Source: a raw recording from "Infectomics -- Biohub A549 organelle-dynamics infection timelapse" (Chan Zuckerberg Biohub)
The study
Live human A549 lung adenocarcinoma cells carrying fluorescent reporters are filmed by light-sheet fluorescence and label-free imaging on the Mantis microscope. This marker was filmed with Zika virus at MOI 5 (30 fields, five wells) and in uninfected controls (6 fields, one well).

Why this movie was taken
It is one field of a systematic collection on organelle dynamics during infection, not chosen for any event. This field received Zika virus at MOI 5. Left panel: fluorescence, green = G3BP1 (cytosolic; gathers in stress granules), magenta = pAL17, a viral infection reporter. From general knowledge, not the record, such sensors are anchored in the endoplasmic reticulum and move into the nucleus once cut by the viral protease. Right panel: label-free phase of the same field, one plane. 55 frames, 30 min apart, 3 to 30 h after infection (taking the archive's 'hours post perturbation' as the first frame); 0.227 µm per pixel. Fluorescence is a projection that may not span the cells' whole depth, shown with gamma 0.7 and fixed contrast; the brightest parts can saturate. Bleaching, drift and focus are uncorrected. Fields of one well can overlap.

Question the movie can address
Do the distributions of G3BP1 and the infection reporter, and the cells' appearance, change over this period, and if so when and in which cells?

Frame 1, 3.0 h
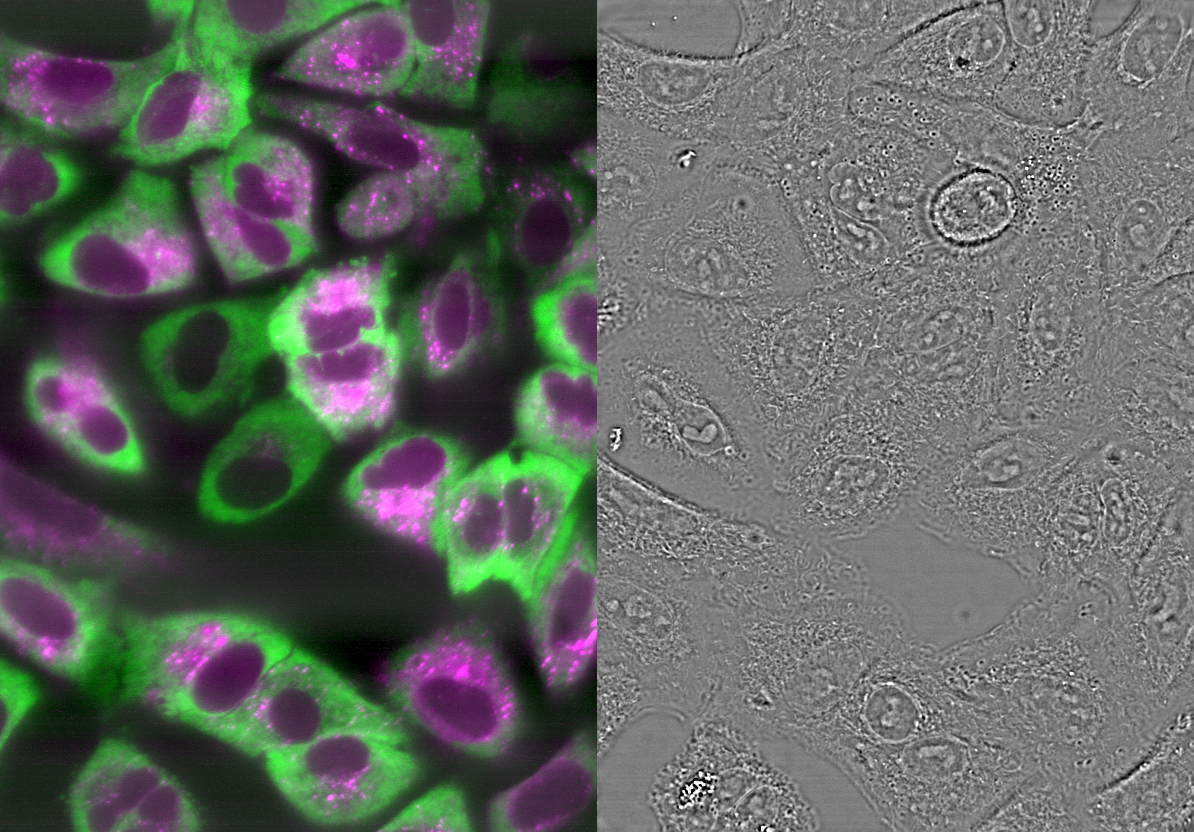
These A549 lung epithelial cells carry two readouts of infection. G3BP1 is an RNA-binding protein that stays dispersed in the cytosol while translation runs normally. When stress stalls translation, for example through PKR sensing double-stranded RNA, G3BP1 condenses with the released mRNAs into stress granules. In other work, Zika virus often blunts this response and uses G3BP1 for its own replication. Zika translates and replicates its genome on ER membranes, where its NS2B-NS3 protease should cut pAL17 and free the reporter to enter the nucleus. The movie can therefore test when protease activity appears in each cell, and whether granules or cell damage follow.

At 3 h the cells look largely unstressed. G3BP1 fills the cytoplasm smoothly and is excluded from nuclei, with no clear granules. Most cells hold pAL17 in juxtanuclear patches and puncta, probably ER- or Golgi-related membranes or vesicles, but their nuclei already carry a dim, even signal. Because viral protease should still be scarce, this is probably baseline leakage or out-of-focus light, so infection must be judged by a rise within each cell. Two neighbouring central cells have almost no pAL17 and may report poorly. Phase shows flat, spread cells with distinct nucleoli; one rounded cell may be dividing or loosely attached.

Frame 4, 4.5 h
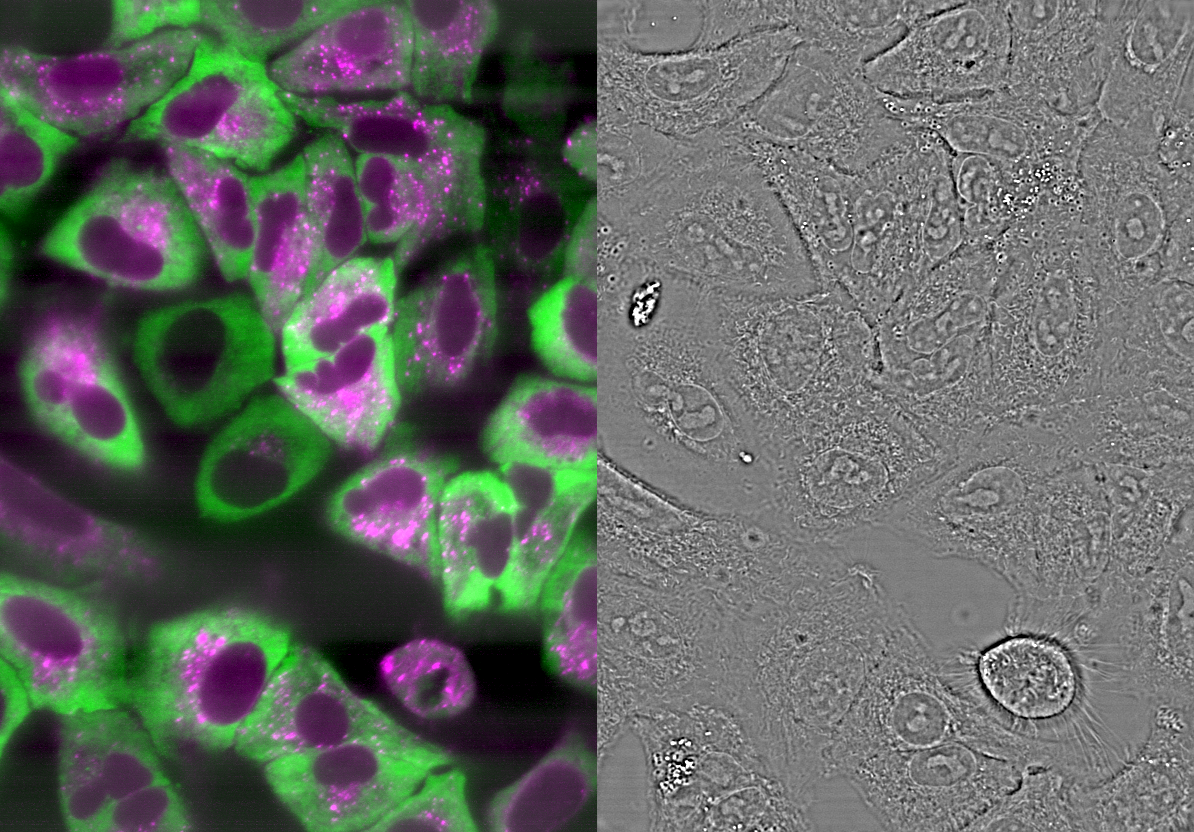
Cell division continues normally at this early stage. The rounded cell noted at 3 h was probably late in mitosis: within half an hour two nuclei occupy its place, and by 4.5 h these probable daughters have flattened between their neighbours. A G3BP1-poor cell near the gap in the monolayer was still spread at 4.0 h but has rounded up by 4.5 h. Its retraction fibres still hold the substrate, and its nuclear pAL17 has given way to a dark central region, as expected if the nuclear envelope has broken down and condensed chromosomes exclude the reporter. Death is a less likely reading, because the cell shows no blebs or fragments; the next frames should decide.

In one central cell, the juxtanuclear pAL17 patch breaks into coarser puncta spread around the nucleus, probably vesicle or endomembrane rearrangement. No interphase nucleus clearly gains pAL17, and G3BP1 stays diffuse, so the movie shows neither detectable protease activity nor stress granules yet.

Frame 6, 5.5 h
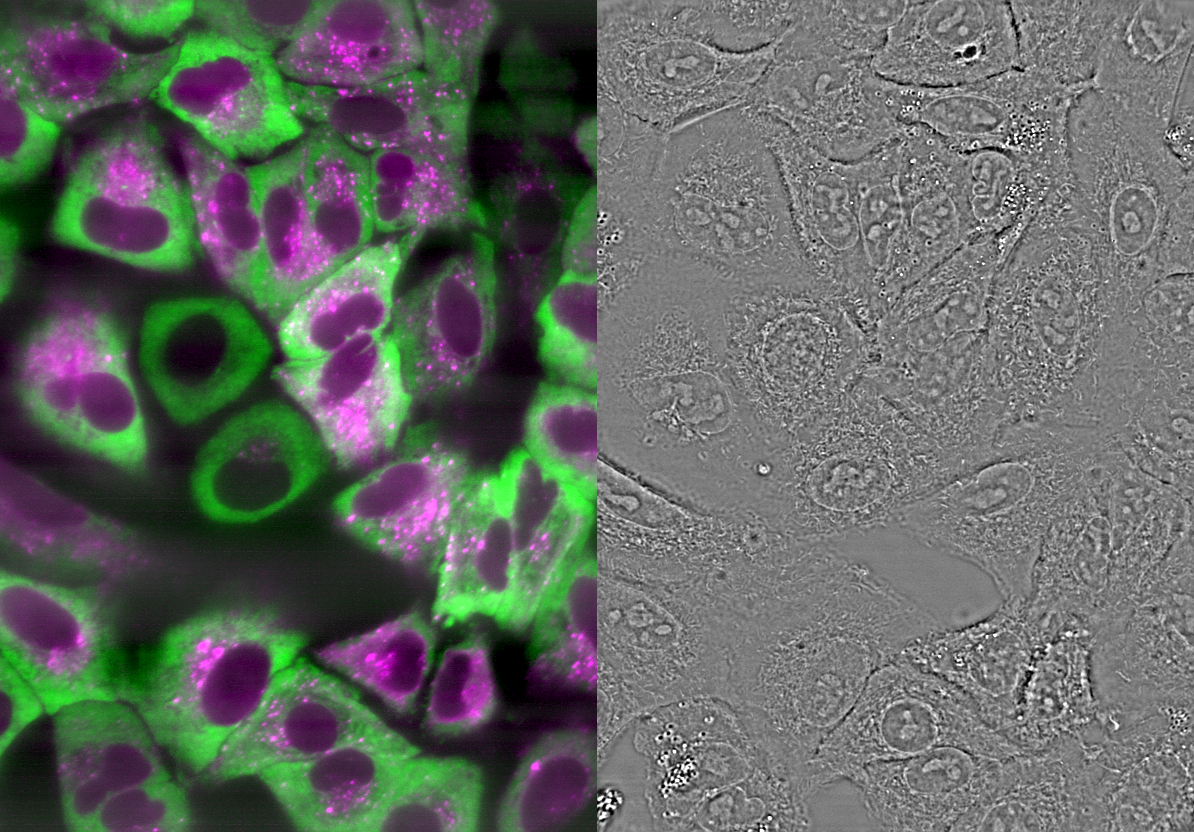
The rounded cell beside the gap completes mitosis, which confirms division rather than death. By 5.0 h it has split into two small, still thick daughters, and by 5.5 h both are flattening back onto the substrate, one of them pulled out into a triangle. Cytokinesis thus took under half an hour, while respreading is slower.

As the daughters' nuclei re-form and enlarge, pAL17 evenly fills them again, and its bright membrane signal gathers next to each nucleus, probably as endomembranes such as the Golgi reassemble. This refilling suggests that some baseline nuclear pAL17 is a real soluble pool, re-imported once the envelope closes, rather than only out-of-focus light. The dark nuclei of the two reporter-poor cells fit this too. Nuclear gain after mitosis therefore should not be read as viral cleavage.

In non-dividing cells, nuclear pAL17 does not clearly rise, and G3BP1 remains dispersed without stress granules, so infection has no visible effect yet.

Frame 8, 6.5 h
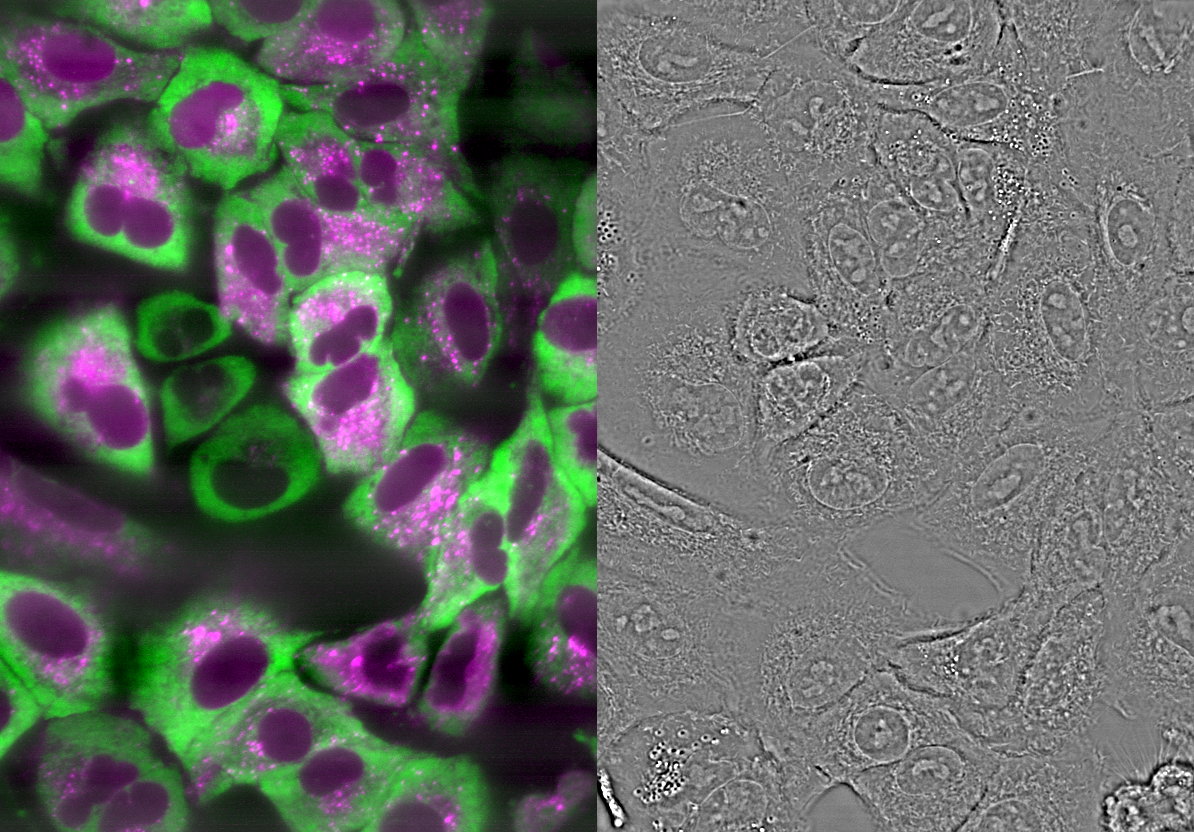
One of the two reporter-poor central cells divides, so the cell cycle is still running about six hours after virus was added. By 6.0 h it has rounded into a refractile sphere with a band-like interior in phase, probably aligned chromosomes, and G3BP1 has spread through the former nuclear region, as expected once the nuclear envelope breaks down. By 6.5 h two small daughters lie side by side, and G3BP1 is again excluded from their re-formed nuclei. Both stay nearly free of pAL17, so low reporter content is inherited and these cells may be poor infection sensors.

A cell at the lower right edge of the field retracts by 6.0 h and has a lumpy, blebbed outline by 6.5 h. This could be early death or blebbing during mitosis; it is only partly in view, and one such cell cannot be pinned on the virus.

A first hint of reporter release appears near the top edge: a non-dividing cell there has gained about half again as much nuclear pAL17 since 5.0 h, while the nuclei of the bright central pair stay level. Its nucleus also moves and changes shape, so the rise must continue to count as cleavage. G3BP1 forms no granules.

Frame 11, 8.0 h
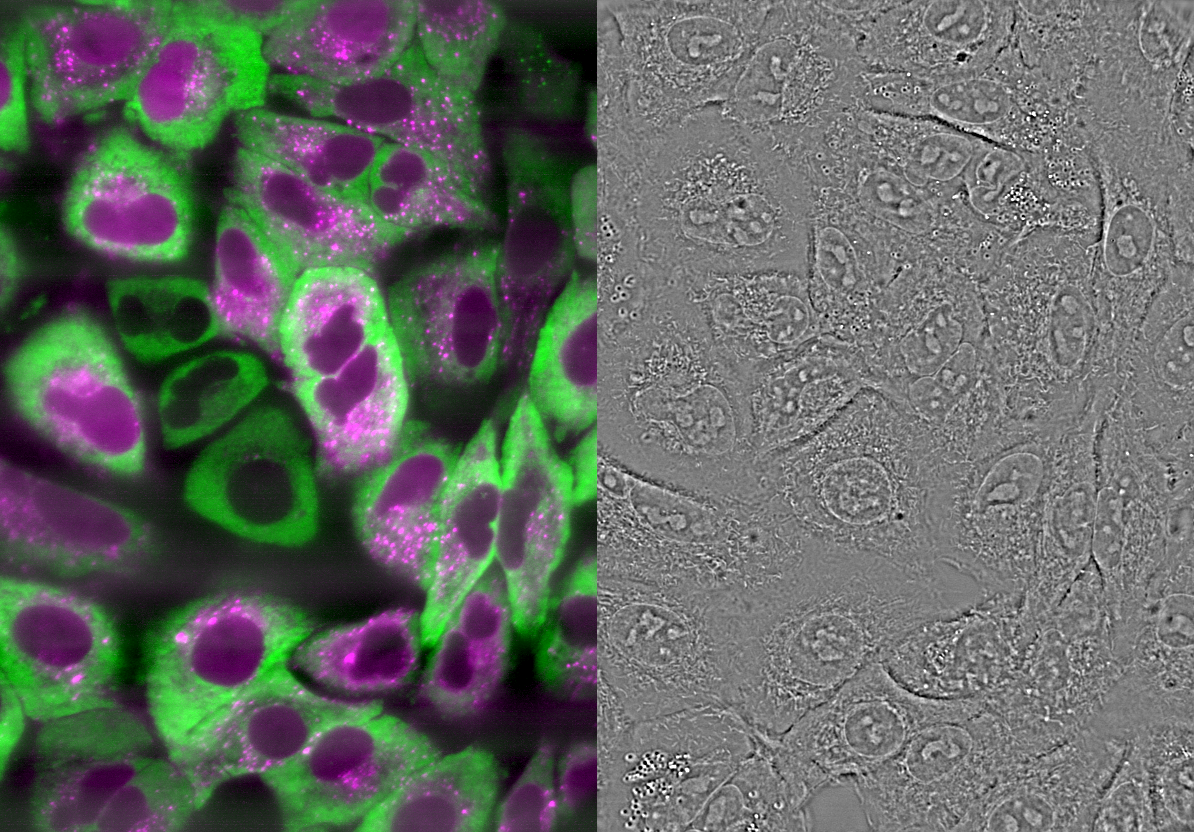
Viral protease has probably become active in a few cells, while others still cycle and spread about eight hours after virus was added. Three non-dividing cells toward the left, upper left and top edge have nearly doubled their nuclear pAL17 since 5.0 h, climbing through successive half-hour frames, whereas the nuclei of the bright central pair stay level or fall. Changes in nuclear shape or focus would not raise three separate nuclei together and spare their neighbours, and none of the three has divided. In other A549 cells carrying a different Zika protease sensor, nuclear entry was first seen 8 to 9.5 h after infection (PMC5850402), so the timing also fits cleavage.

The blebbed cell at the lower right edge was probably completing division, not dying: by 7.0 h two smooth, elongated cells lie there, and by 8.0 h they have flattened. The reporter-poor daughters also flatten between their neighbours, regaining broad G3BP1-filled cytoplasm around lobed nuclei that remain almost empty of pAL17.

G3BP1 stays diffuse in nearly all cells. One very dim cell near the upper right corner shows fine G3BP1 puncta at 8.0 h; these could be early stress granules or nonspecific vesicle signal, and they need to persist to count.

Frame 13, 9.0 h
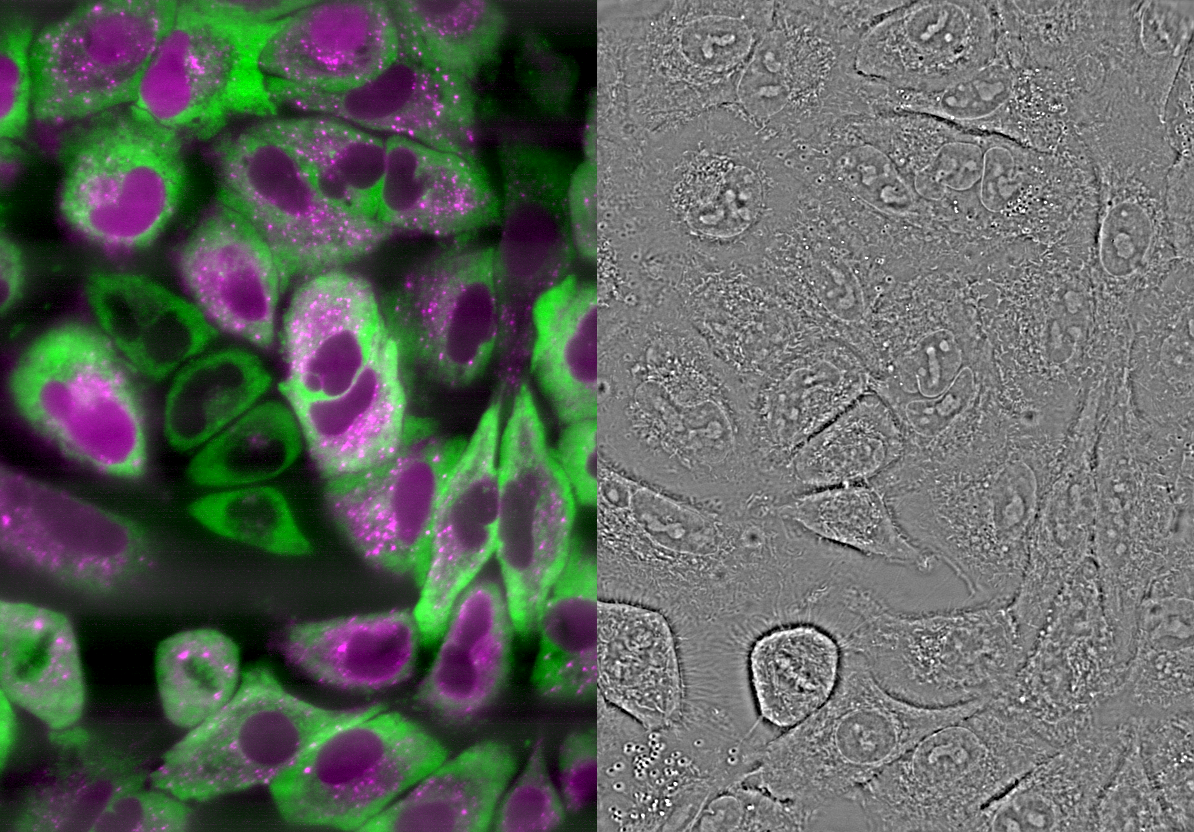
Three neighbouring cells enter mitosis within an hour, so about nine hours after virus was added the infection has not blocked the cell cycle. The second original reporter-poor cell rounds up by 8.5 h, with G3BP1 mixing into its nuclear region. By 9.0 h it has become two flattening daughters with G3BP1-free nuclei, and both remain nearly free of pAL17.

Two pAL17-positive cells below the gap follow. Their nuclear pAL17 disperses, probably because envelope breakdown releases the soluble pool into the whole cell. By 9.0 h each contains a dark bar that excludes G3BP1, consistent with a metaphase plate. A few bright pAL17 puncta persist, so some reporter-bearing membranes stay clustered through mitosis.

The left and upper-left interphase cells keep filling their nuclei with pAL17, which has now about doubled since 5.5 h without division, while the bright central pair stays flat. Protease cleavage is therefore the likeliest cause, although pAL17 reports it only indirectly. These cells still hold smooth G3BP1, so reporter release comes before any visible granules in them. The fine puncta in the dim upper-right cell are almost gone by 8.5 h, which argues against sustained stress granules.

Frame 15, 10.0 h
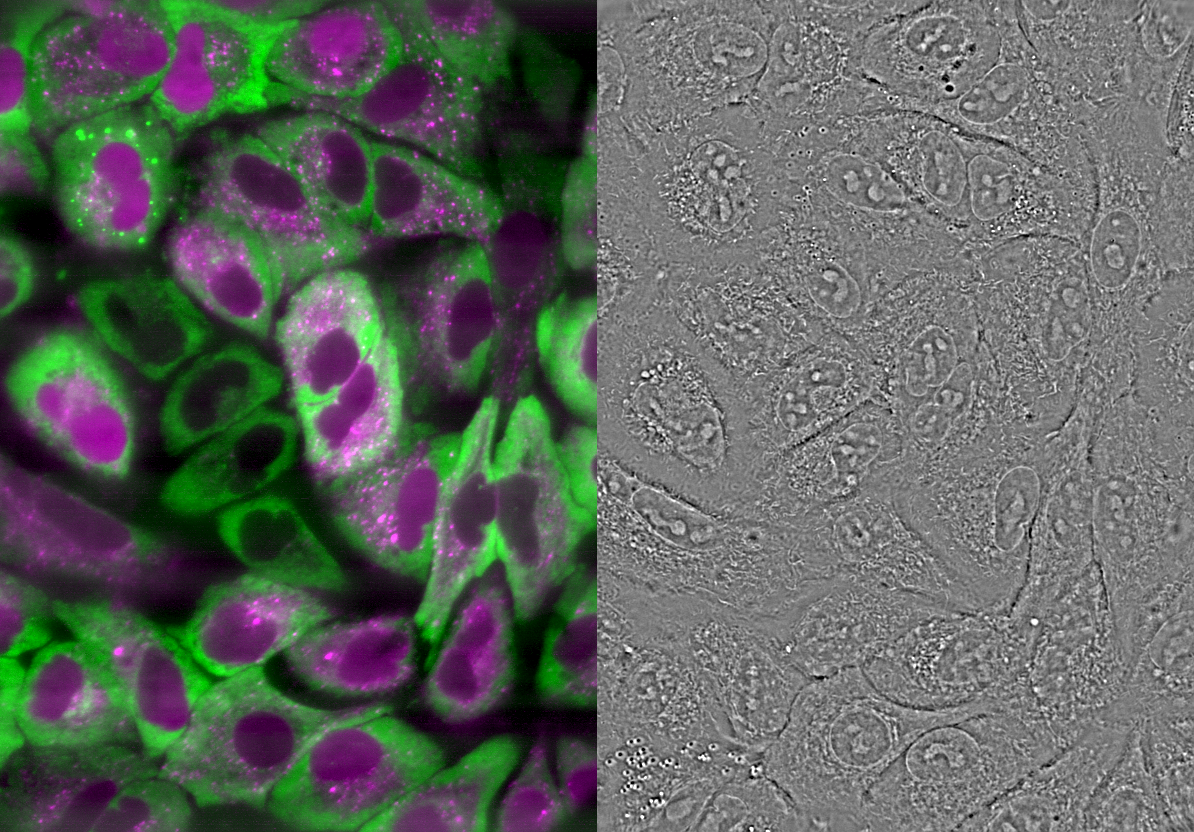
One infected-looking cell now mounts a stress response. In the upper-left cell with strong nuclear pAL17, G3BP1 is diffuse at 9.5 h, but by 10.0 h it has gathered into a dozen or more bright, round foci around the cytoplasm while the diffuse pool between them dims. Existing G3BP1 has therefore probably condensed with RNA within half an hour. Viral double-stranded RNA acting through PKR would make these stress granules. A549 cells given double-stranded RNA instead form smaller, rounder G3BP1 bodies as RNase L degrades mRNA (PMC10830107), and G3BP1 alone cannot tell the two apart. The bright nucleus fits protease activity, but the link is not proven. The adjacent upper-left cell keeps smooth G3BP1, with puncta only in pAL17, and the other bright-nucleus cell lower on the left also stays smooth, so high nuclear pAL17 alone does not predict granules.

Meanwhile, both metaphase cells below the gap have divided by 9.5 h. Their daughters have pAL17-filled nuclei and spread into the gap, largely closing it. Cell division and a stress response thus coexist in neighbouring cells, consistent with uneven timing of infection.

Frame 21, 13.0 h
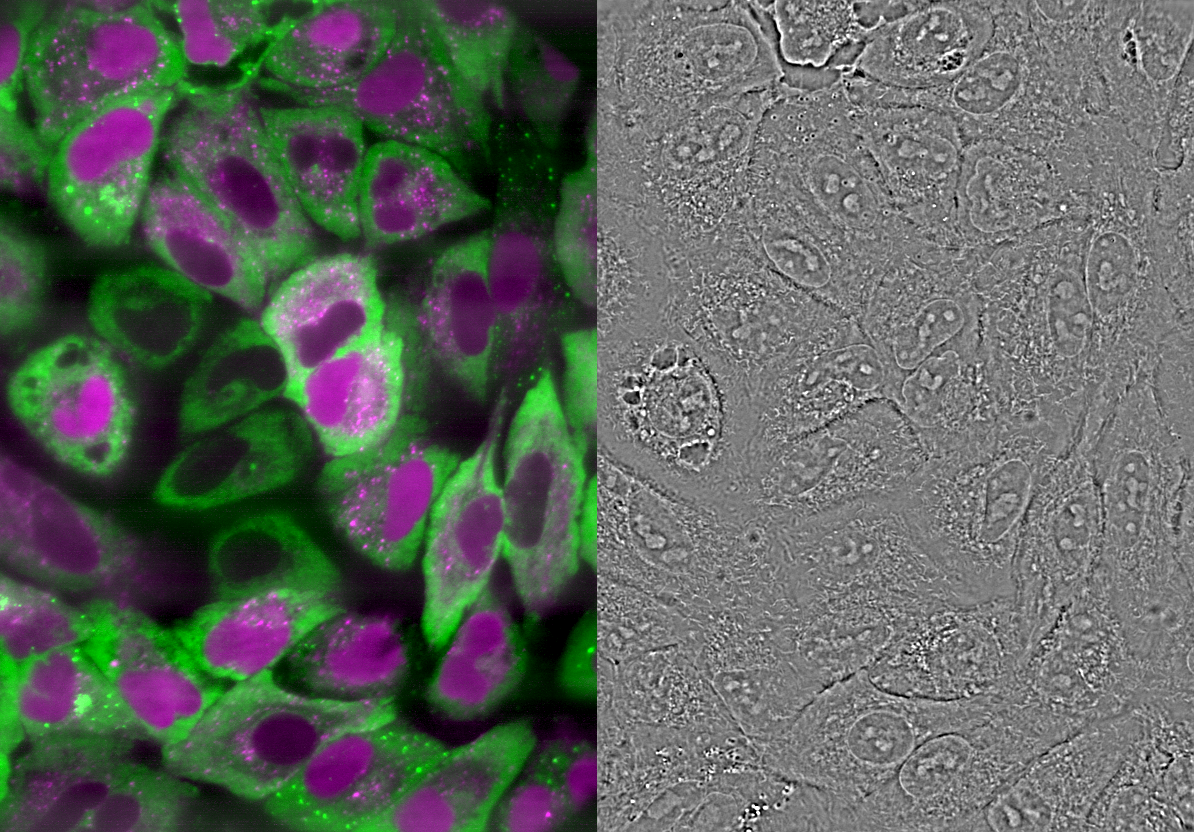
Viral protease activity now reaches more cells. The lower cell of the bright central pair more than doubles its nuclear pAL17 between 10.0 and 13.0 h without dividing, while its neighbour's nucleus stays dark. Mitotic refilling or a field-wide imaging change cannot easily explain this, so the cell is probably cleaving the reporter. The cell to its lower right also brightens without dividing. Several lower-left nuclei do so too, but these cells were born at 9.5 h, so refilling contributes there.

G3BP1 assembles quickly in one of those newborn cells: scattered foci appear by 10.5 h and a compact juxtanuclear mass by 11.0 h, which stays beside its nucleus. Mitosis therefore does not protect against the response. The upper-left cell keeps its foci, now with a patch gathered beside the nucleus, while puncta appear in a few other cells, including near the lower edge.

Damage follows in cells whose nuclei were already bright. A cell at the top edge develops large G3BP1-free vacuoles by 10.5 h, then pulls away from its neighbours by 13.0 h. The smooth-G3BP1 cell on the left vacuolates between 12.5 and 13.0 h. In other cells, Zika swells the ER into vacuoles before paraptosis-like death; that is plausible here but unproven. The left cell vacuolates without obvious granules, so they are not required for vacuolation.

